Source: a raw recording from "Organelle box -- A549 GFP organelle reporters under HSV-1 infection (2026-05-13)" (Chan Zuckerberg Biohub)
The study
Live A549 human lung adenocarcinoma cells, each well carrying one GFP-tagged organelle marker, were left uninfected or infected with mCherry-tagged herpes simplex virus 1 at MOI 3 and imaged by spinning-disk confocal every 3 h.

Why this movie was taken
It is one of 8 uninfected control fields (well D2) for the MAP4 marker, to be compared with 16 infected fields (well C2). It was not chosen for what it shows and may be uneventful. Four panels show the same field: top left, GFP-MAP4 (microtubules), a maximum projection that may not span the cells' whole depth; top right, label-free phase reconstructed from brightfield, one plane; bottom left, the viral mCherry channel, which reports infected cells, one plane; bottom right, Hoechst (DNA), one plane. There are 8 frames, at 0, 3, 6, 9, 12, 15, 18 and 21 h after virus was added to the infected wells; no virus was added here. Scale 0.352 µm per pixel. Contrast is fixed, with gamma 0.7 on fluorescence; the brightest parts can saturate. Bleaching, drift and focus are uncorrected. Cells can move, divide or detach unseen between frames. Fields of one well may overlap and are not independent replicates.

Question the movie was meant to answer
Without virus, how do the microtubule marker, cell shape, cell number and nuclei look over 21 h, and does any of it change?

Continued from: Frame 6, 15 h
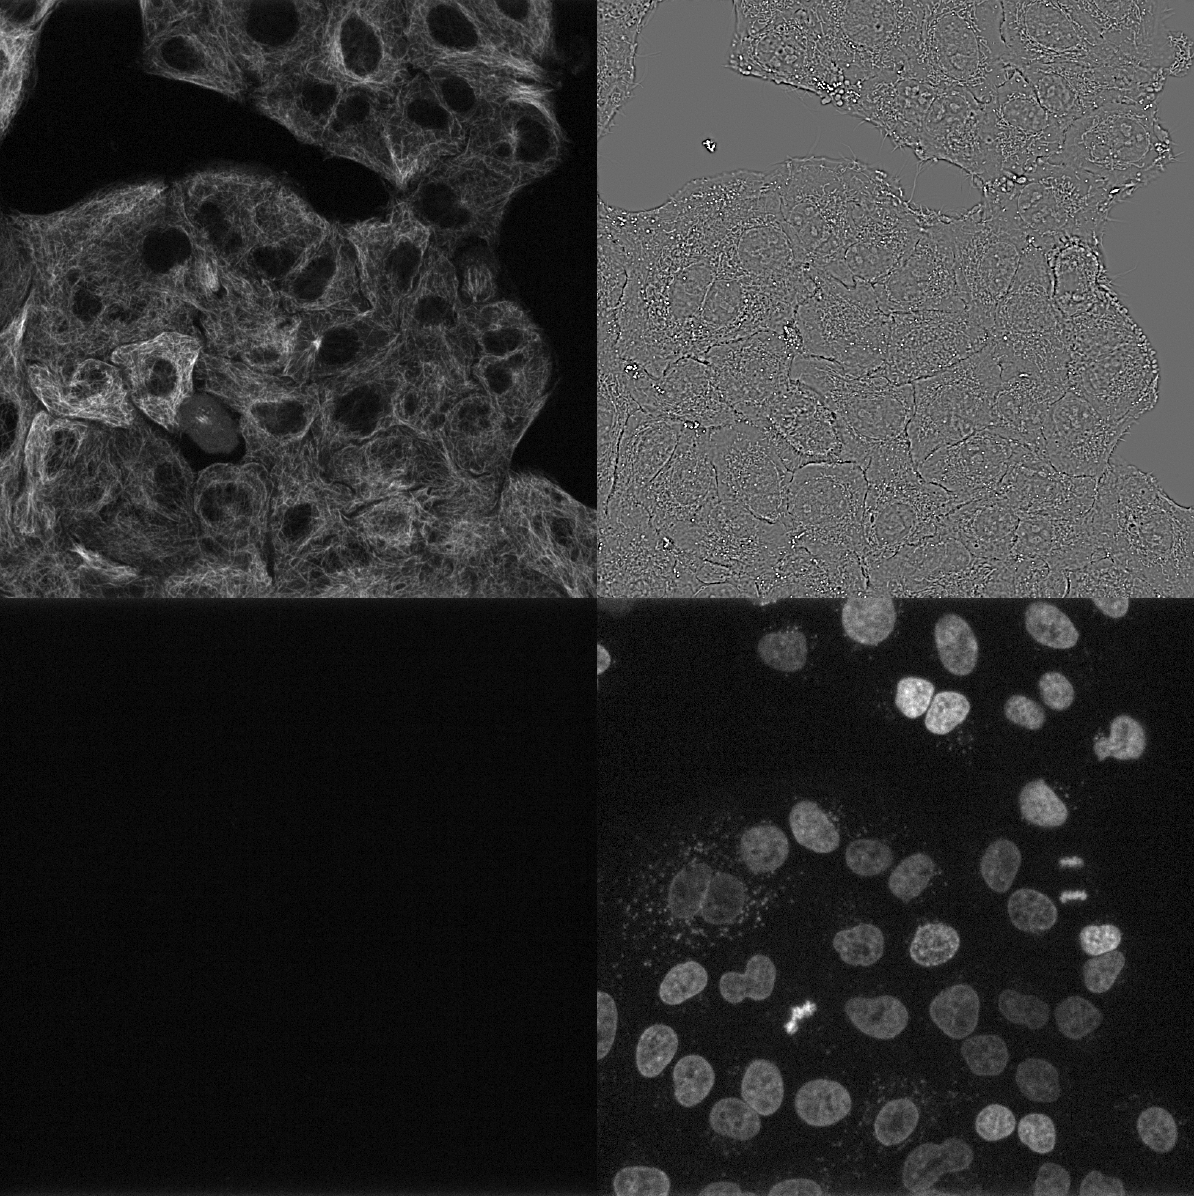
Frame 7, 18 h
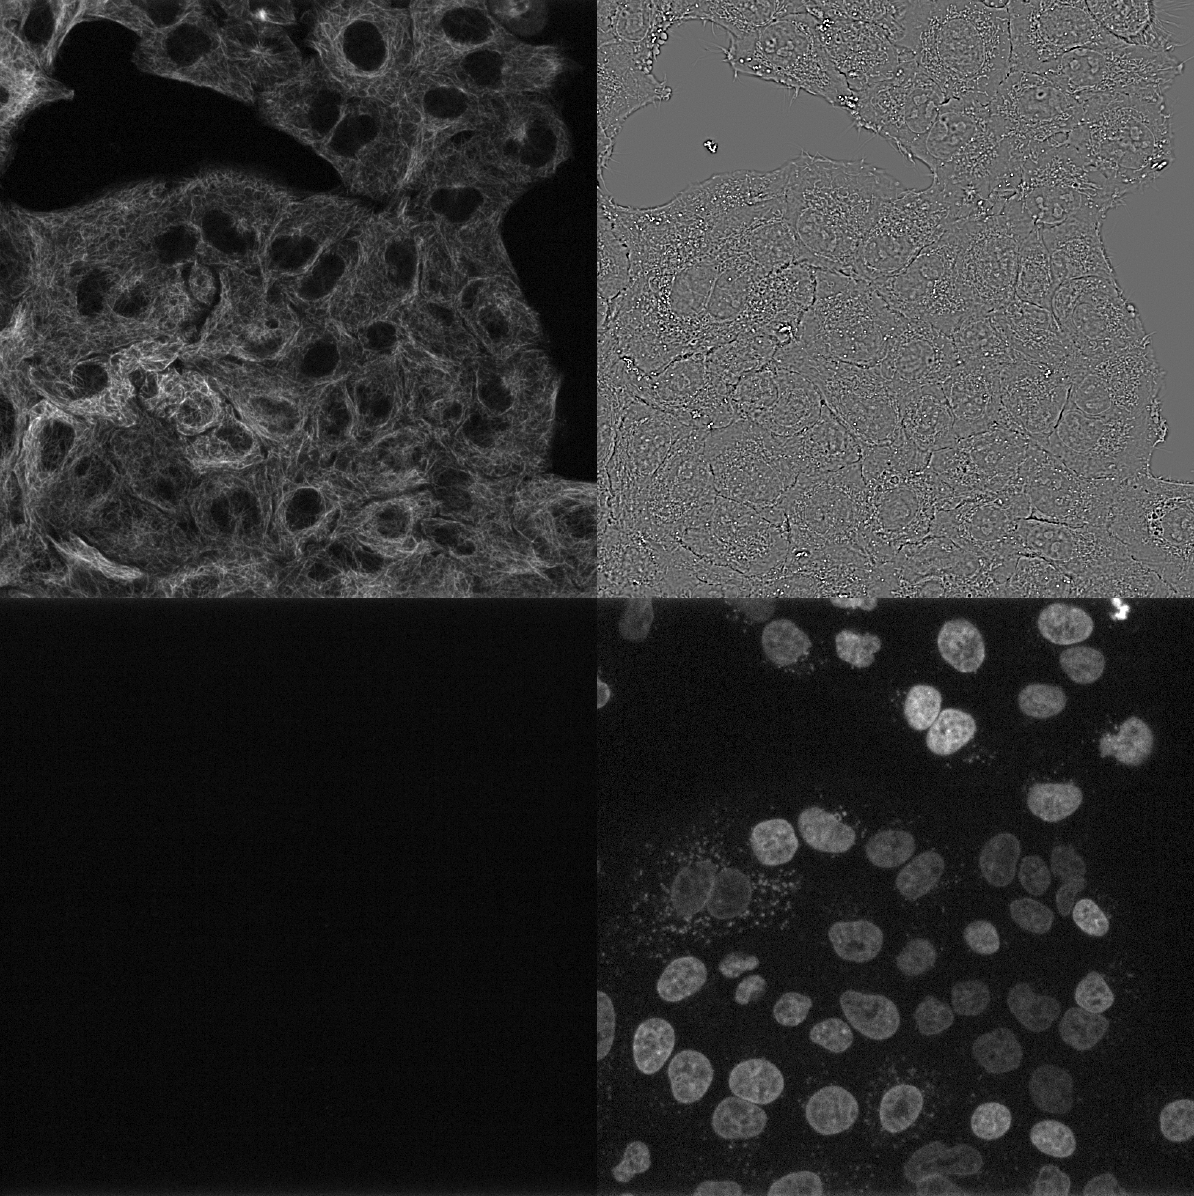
Dividing cells return to interphase as others enter mitosis. The rounded, MAP4-diffuse cell has become two flattened daughters with bright filamentous meshes, so its array was rebuilt within 3 h. The speckled nucleus has given way to two smaller nuclei about 24 µm apart, supporting the prophase reading, and a large nucleus below it has also been replaced by two. In the upper island, another large nucleus has been replaced by two small, lumpy ones, each near a bright MAP4 focus, one with a clear radial array; these are probably newly divided daughters regrowing their interphase arrays.

In the neighbouring MAP4-bright cell, two small, curved nuclei replace the bilobed one, probably after an unseen division, although separation of its lobes is possible. Where the right-edge cell was in anaphase, three nuclear profiles now lie. A MAP4-lined border separates the lowest from the other two, so the upper pair are the likelier daughters and the third probably belongs to a neighbour.

At the top edge, a cell has condensed its chromosomes and rounded up. MAP4 is dim through its cytoplasm but bright around the chromosomes, probably on the forming spindle, so MAP4 clearly stays on some mitotic microtubules. Cells have joined across the top of the gap and broadened the bridge at its other end, narrowing it from both sides. The binucleate cell remains undivided.

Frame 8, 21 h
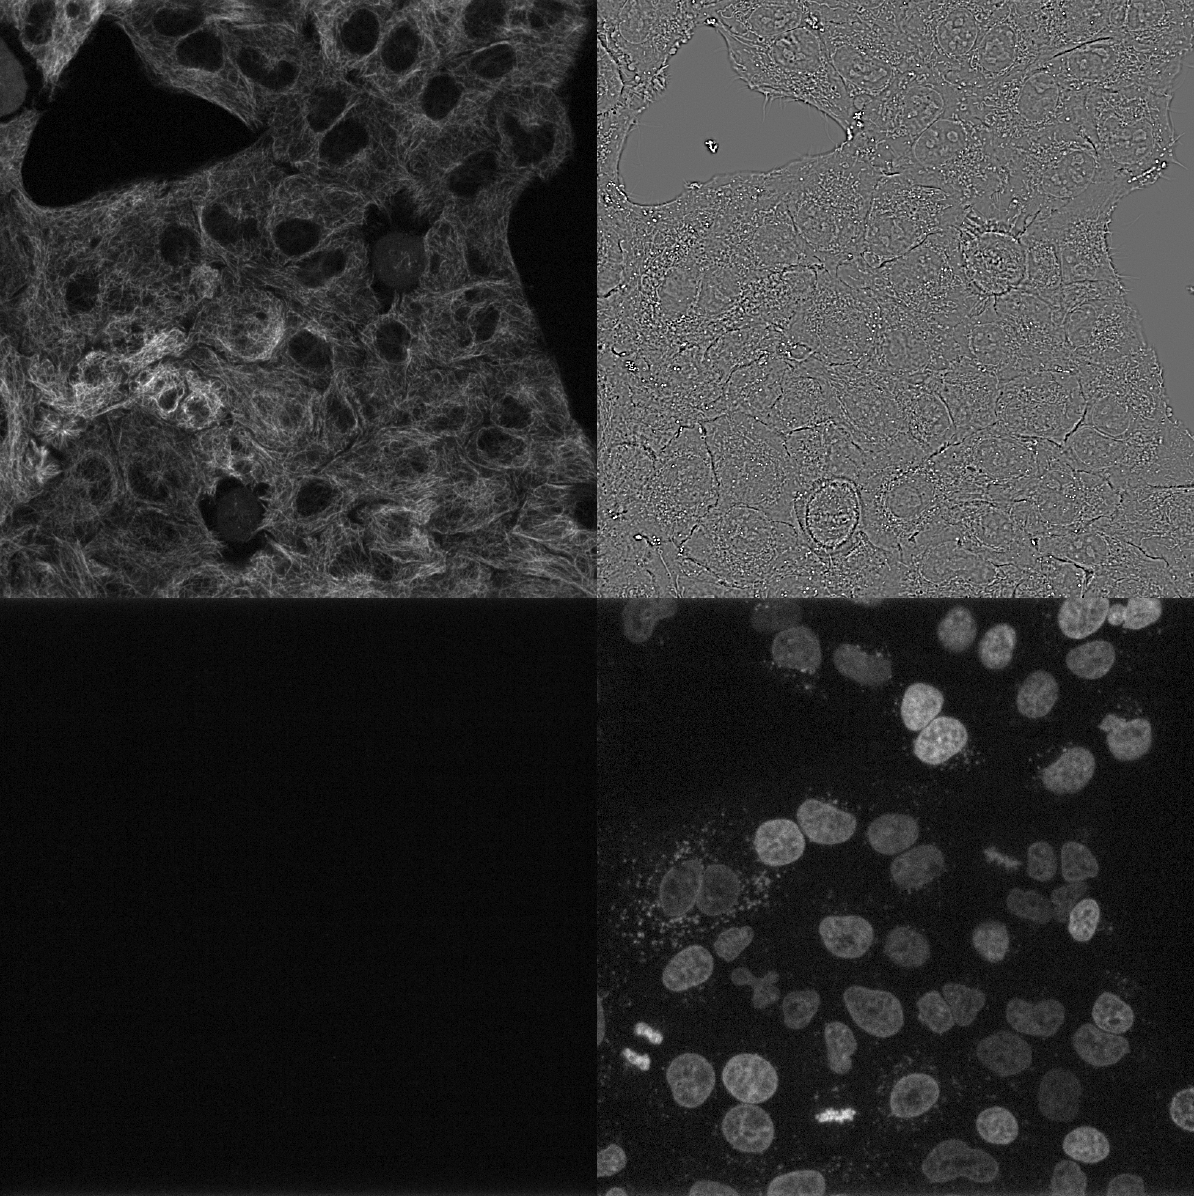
The system is still proliferating and closing its gap at 21 h. Two cells that were flat at 18 h have rounded up with edge-on metaphase plates, and phase shows retraction fibres around the upper one. MAP4 is mostly diffuse in both, with a few short streaks, while their interphase neighbours keep filaments. At the left, an interphase nucleus has given way to an anaphase pair about 10 µm apart. This cell is barely raised in phase, and MAP4 marks two bright radiating arrays with a dark cleft between them, probably the cleavage furrow, so flatness keeps its microtubules in view. At the left edge, beside the gap, another cell with smooth, diffuse MAP4 has drawn away from its neighbours and may be mitotic, but its chromosomes are out of the field. In the upper island, the large nucleus has become two, so that cell probably divided unseen.

The top-edge mitotic cell has flattened; a nucleus there has a small round companion, possibly a micronucleus from a missegregated chromosome. The MAP4-bright cell's two nuclei have moved apart, favouring division, though one is now strongly lobed.

Upper and central islands have joined along the gap's narrow end, probably through spreading and crowding. The binucleate cell never visibly divided. Without virus, cell number and coverage rose, and MAP4 alternated between interphase meshes and mitotic arrays in a diffuse background, with no field-wide collapse.

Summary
These A549 cells form adherent islands in which interphase microtubules spread as dense MAP4-marked meshes around the nuclei. The cells divide, flatten and spread into free space, raising coverage in phase from about 68% to 91%. Openings in the lower field were mostly closed by 6 h; the upper gap shrank from about 5,700 µm² at 3 h to 2,200 µm² at 21 h as daughters settled along it and islands joined, but it remained open.

Mitotic figures appeared at 3, 9, 12, 15, 18 and 21 h, with a prophase-like cell at 6 h. Each rounded mitotic cell followed to the next frame had flattened, and most had two clear daughters, so none showed prolonged arrest. The interphase mesh disappeared at mitosis. MAP4 was mostly diffuse in metaphase cells, with spindle-like streaks in several, bright around the chromosomes of an early mitotic cell at 18 h, and on fibres in all four anaphase cells; daughters regained meshes. Mitotic phosphorylation is known to lower MAP4's microtubule affinity [PMC7479186], but in the roundest cells the MAP4 disc was narrower than the phase outline, so the slab probably missed much of the spindle. The binucleate cell remained undivided throughout.

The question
Without virus, most cells keep filamentous MAP4 meshes, with transient remodelling at mitosis and no field-wide collapse. Cells rounded to divide and then flattened. Nuclear profiles rose from roughly 35 to about 60 by approximate count, mainly through division, though cells also crossed the field edges. Nuclei stayed mostly oval, with some lobed, and the viral channel stayed blank. Cytoplasmic Hoechst puncta became more numerous across the field.

The movie answers clearly for proliferation and persistence of the network (0, 6, 15 and 21 h), and partly for MAP4 amount and fine architecture: the imaged plane apparently shifted after 0 h, bleaching is uncorrected and crowding increased. A second field of this well also filled in and gained puncta, but one well cannot show well-to-well variation or a difference from infection.

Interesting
1. The large binucleate cell stayed undivided for 21 h and had the densest halo of extranuclear Hoechst puncta. It could be arrested or senescent, with dye in lysosomes or on mitochondrial DNA. Puncta also increased steeply in other cells and in another control field, so their rise alone is not evidence of senescence. Longer tracking, p21 and senescence staining, and lysosome and TFAM co-labelling would test this.

2. A lobed-nucleus cell divided between 6 and 9 h, and one daughter kept a budded nucleus to 21 h. A lineage-linked lamina defect or chromosome missegregation could explain this. I am confident that the shape persisted, but not that it was inherited. Faster lineage imaging with lamin and centromere markers would help.

3. MAP4 looked diffuse in most metaphase cells but fibrous in every anaphase cell from 9 h on. Timed rebinding is possible, but spindle streaks at metaphase and the position of the slab in round cells make geometry at least as likely. Full-depth imaging every minute with a tubulin marker, plus phosphosite-mutant MAP4, could separate the two.

